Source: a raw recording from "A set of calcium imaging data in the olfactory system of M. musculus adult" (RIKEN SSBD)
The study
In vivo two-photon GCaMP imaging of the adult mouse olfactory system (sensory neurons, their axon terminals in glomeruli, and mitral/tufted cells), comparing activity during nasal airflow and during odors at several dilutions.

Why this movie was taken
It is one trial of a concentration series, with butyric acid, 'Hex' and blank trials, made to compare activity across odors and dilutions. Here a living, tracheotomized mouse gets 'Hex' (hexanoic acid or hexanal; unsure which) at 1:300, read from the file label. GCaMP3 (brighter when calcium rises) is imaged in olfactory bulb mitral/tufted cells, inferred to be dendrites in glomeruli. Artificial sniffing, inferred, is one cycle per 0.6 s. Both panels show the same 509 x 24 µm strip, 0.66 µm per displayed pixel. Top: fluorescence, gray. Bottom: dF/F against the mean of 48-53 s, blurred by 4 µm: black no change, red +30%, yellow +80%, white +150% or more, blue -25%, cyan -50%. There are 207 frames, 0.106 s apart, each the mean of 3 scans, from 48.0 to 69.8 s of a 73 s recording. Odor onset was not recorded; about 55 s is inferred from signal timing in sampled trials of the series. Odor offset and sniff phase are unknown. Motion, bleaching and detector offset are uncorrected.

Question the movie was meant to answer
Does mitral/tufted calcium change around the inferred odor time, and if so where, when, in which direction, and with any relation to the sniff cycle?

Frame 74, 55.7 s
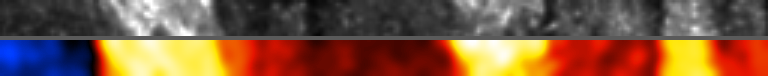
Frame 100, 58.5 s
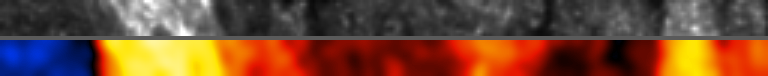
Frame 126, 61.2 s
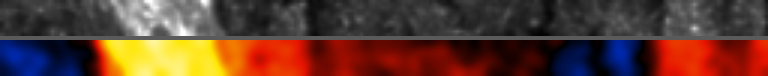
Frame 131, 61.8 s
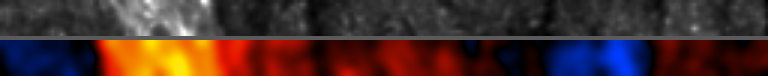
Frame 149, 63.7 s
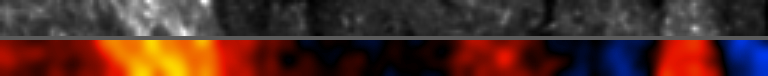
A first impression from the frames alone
Odor moves the opposite-end tuft from just behind the first tuft to nearly opposite it in the sniff cycle, and the timing returns afterward. Seen: before odor this tuft peaks less than 0.1 s after the first tuft. From about 56.7 s its small peaks fall in the first tuft's troughs, and from 62.6 s it follows by about 0.1 s again. The first tuft's peaks continue on the same 0.6 s grid throughout, so the pump was not reset. Inference: odor reversibly changes sniff phase in one glomerulus, through receptor saturation, recurrent inhibition or a different mix of mitral and tufted dendrites. Alternative: on a high, falling plateau, inhibition carves a trough at the normal excitation time, so the apparent delay is really a sign reversal of the sniff-locked component.

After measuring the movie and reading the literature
Strong odor shifts sniff timing between glomeruli
In one mouse, two of two trials with a strong odor reversibly widened the timing gap between two sniff-locked spots in the smell center of the brain, partly because one spot peaked earlier and partly because the other peaked later, while a weaker dose did not widen it.

First, what could not be tested: there is one mouse and one trial per dose, no record of trial order or sniff phase, no unbinned scans, and nothing that separates input from inhibition. One test also came out against the simplest reading: compared with the blank trial, B is not late during strong odor.

Clean airflow alone drives a rhythm of about 0.6 s in many glomeruli of this mouse, each with its own timing. The first reader noticed that during odor the right-hand tuft (B) slips from just behind the first tuft (A) to nearly opposite it, then recovers. The widening is real in 2 of 2 strong Hex trials: 0.074, 0.220, 0.082 s at 1:300 and 0.061, 0.256, 0.081 s at 1:100. It is absent at 1:2700 and not significant in the blank. Trend order, neighboring signal, clipping, sub-region and lateral motion do not explain it. Three-scan averaging loses only 5% of the rhythm and cannot shift one region alone; a non-circular injection recovers known shifts.

Two parts of the description fail. A advances 0.079 s while B delays 0.067 s, so over half of the change is A. And neighbor C, hardly changed in mean brightness, delays 0.137 s. 'Nearly opposite' is about 130 degrees.

Dose matters in these trials. A advances equally in 3 of 3 Hex trials. B delays in 2 of 2 strong trials and advances in 1 of 1 weak trial, against either its pre-odor or its post-odor timing; C delays in 3 of 3, more at higher dose. But in the blank B already lags A by about 0.2 s. Its early timing around Hex trials may be a residual-odor or adapted state, from which strong odor moves it back towards its odor-free timing. C's delay survives comparison with the blank; B's does not.

The cause is untested. Loss of early-cycle drive through saturation, or inhibition from earlier glomeruli, would fit B's smaller mean at higher dose. B is not sign-reversed, C may be partly so, and a sum of excitation and delayed inhibition remains possible.

The inferred source paper is titled for phase coding of odor identity; I could not read it. The nearest opened work shows early glomeruli imposing delayed inhibition on later inputs; others find earlier excitation at higher dose. What is left as possibly new is a dose-dependent relative phase between a few glomeruli, so I call it a new case of a known kind.

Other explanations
1. Inhibition carving a trough, or sign reversal on a plateau (first reader's alternative), about 35%; overlaps the inhibition part of the main explanation. A check split the odor ripple into a part in phase with the pre-odor ripple and a quadrature part. B keeps a positive in-phase part (0.70 at 1:300, 0.32 at 1:100), so it is not reversed, and its amplitude holds. C's in-phase part falls to 0.07 and then -0.21, so a partial reversal is compatible in C. In both, a sizeable quadrature part (0.53-0.99) rules out inversion alone, but not a sum of excitation and delayed inhibition.
2. Residual odor or adaptation sets B's 'normal' phase, about 60% as a modifier. For: B lags A by 0.20 s in the blank and 0.26 s before butyric acid, but 0.06-0.11 s before Hex; before Hex 1:300 B is 0.098 s earlier than in the blank; after odor it stays about 1.5 times baseline with a larger ripple. Trial order is inferred; different focus or state between trials is equally possible. If true, the 'return' is to a weak-odor state.
3. Mixed mitral/tufted dendrites or neuropil in the region, about 15%. Against: gap subtraction and four sub-regions agree. Cell types cannot be separated here.
4. Indicator saturation, detrending, clipping or lateral motion, under 5%. Axial motion is untested.

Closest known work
Nearest opened: PMC12236928 (preprint, passages read). Same: early glomeruli drive delayed inhibition that suppresses later inputs, and later activity varies strongly with concentration. Different: single-sniff responses; no steady airflow rhythm changing phase in the passages read. Left as new: only the dose-dependent relative phase of these tufts in one mouse, if the source does not report it.
Iwata et al. 2017 (no PMC text found, not opened): same dataset by inference, same kind of event by title and citing papers; may already report this.
PMC7378796 (opened): sniff-locked calcium; cites phase advance in mitral cells with odor. Same direction as A, not C.
PMC4672005 (opened): mitral/tufted latency changes with concentration and adaptation; cites larger mitral shifts in Fukunaga 2012.
PMC6306510 (opened): excitation latency falls as concentration rises; opposite to C.
PMC8059884 (opened): glutamate input dynamics vary with odor and concentration, an excitatory-input alternative.
PMC6597857 (opened): artificial inhalation; inhalation-linked suppression is rare.
PMC12506969, PMC13116878: opened; airflow responses, citing Iwata.
PMC3027679 (opened): nasal flow rate reshapes rat bulb responses; no dose-phase test in the passages read. PMC7873094 (opened): nothing relevant found.

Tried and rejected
Pump reset: rejected, frequency unchanged and G barely moves. Falling-plateau artefact: rejected by trend order and a non-circular injection. Neighboring-gap contamination, lateral motion and clipping: rejected. A single moving glomerulus: rejected. Simple odor-induced delay of B: narrowed, because it disappears against the blank. Averaging: the 3-scan mean keeps 95% of the 1.67 Hz signal and 81% of its second harmonic, and the third harmonic aliases to 4.4 Hz, not onto the rhythm. A fixed 5/3 Hz grid drifted in the blank, so 1.6715 Hz was used. Could not be run: unbinned scans, trial repeats, real trial order, axial motion, glutamate or receptor-neuron input, other mice. Searches for a reported high-dose phase delay found none.

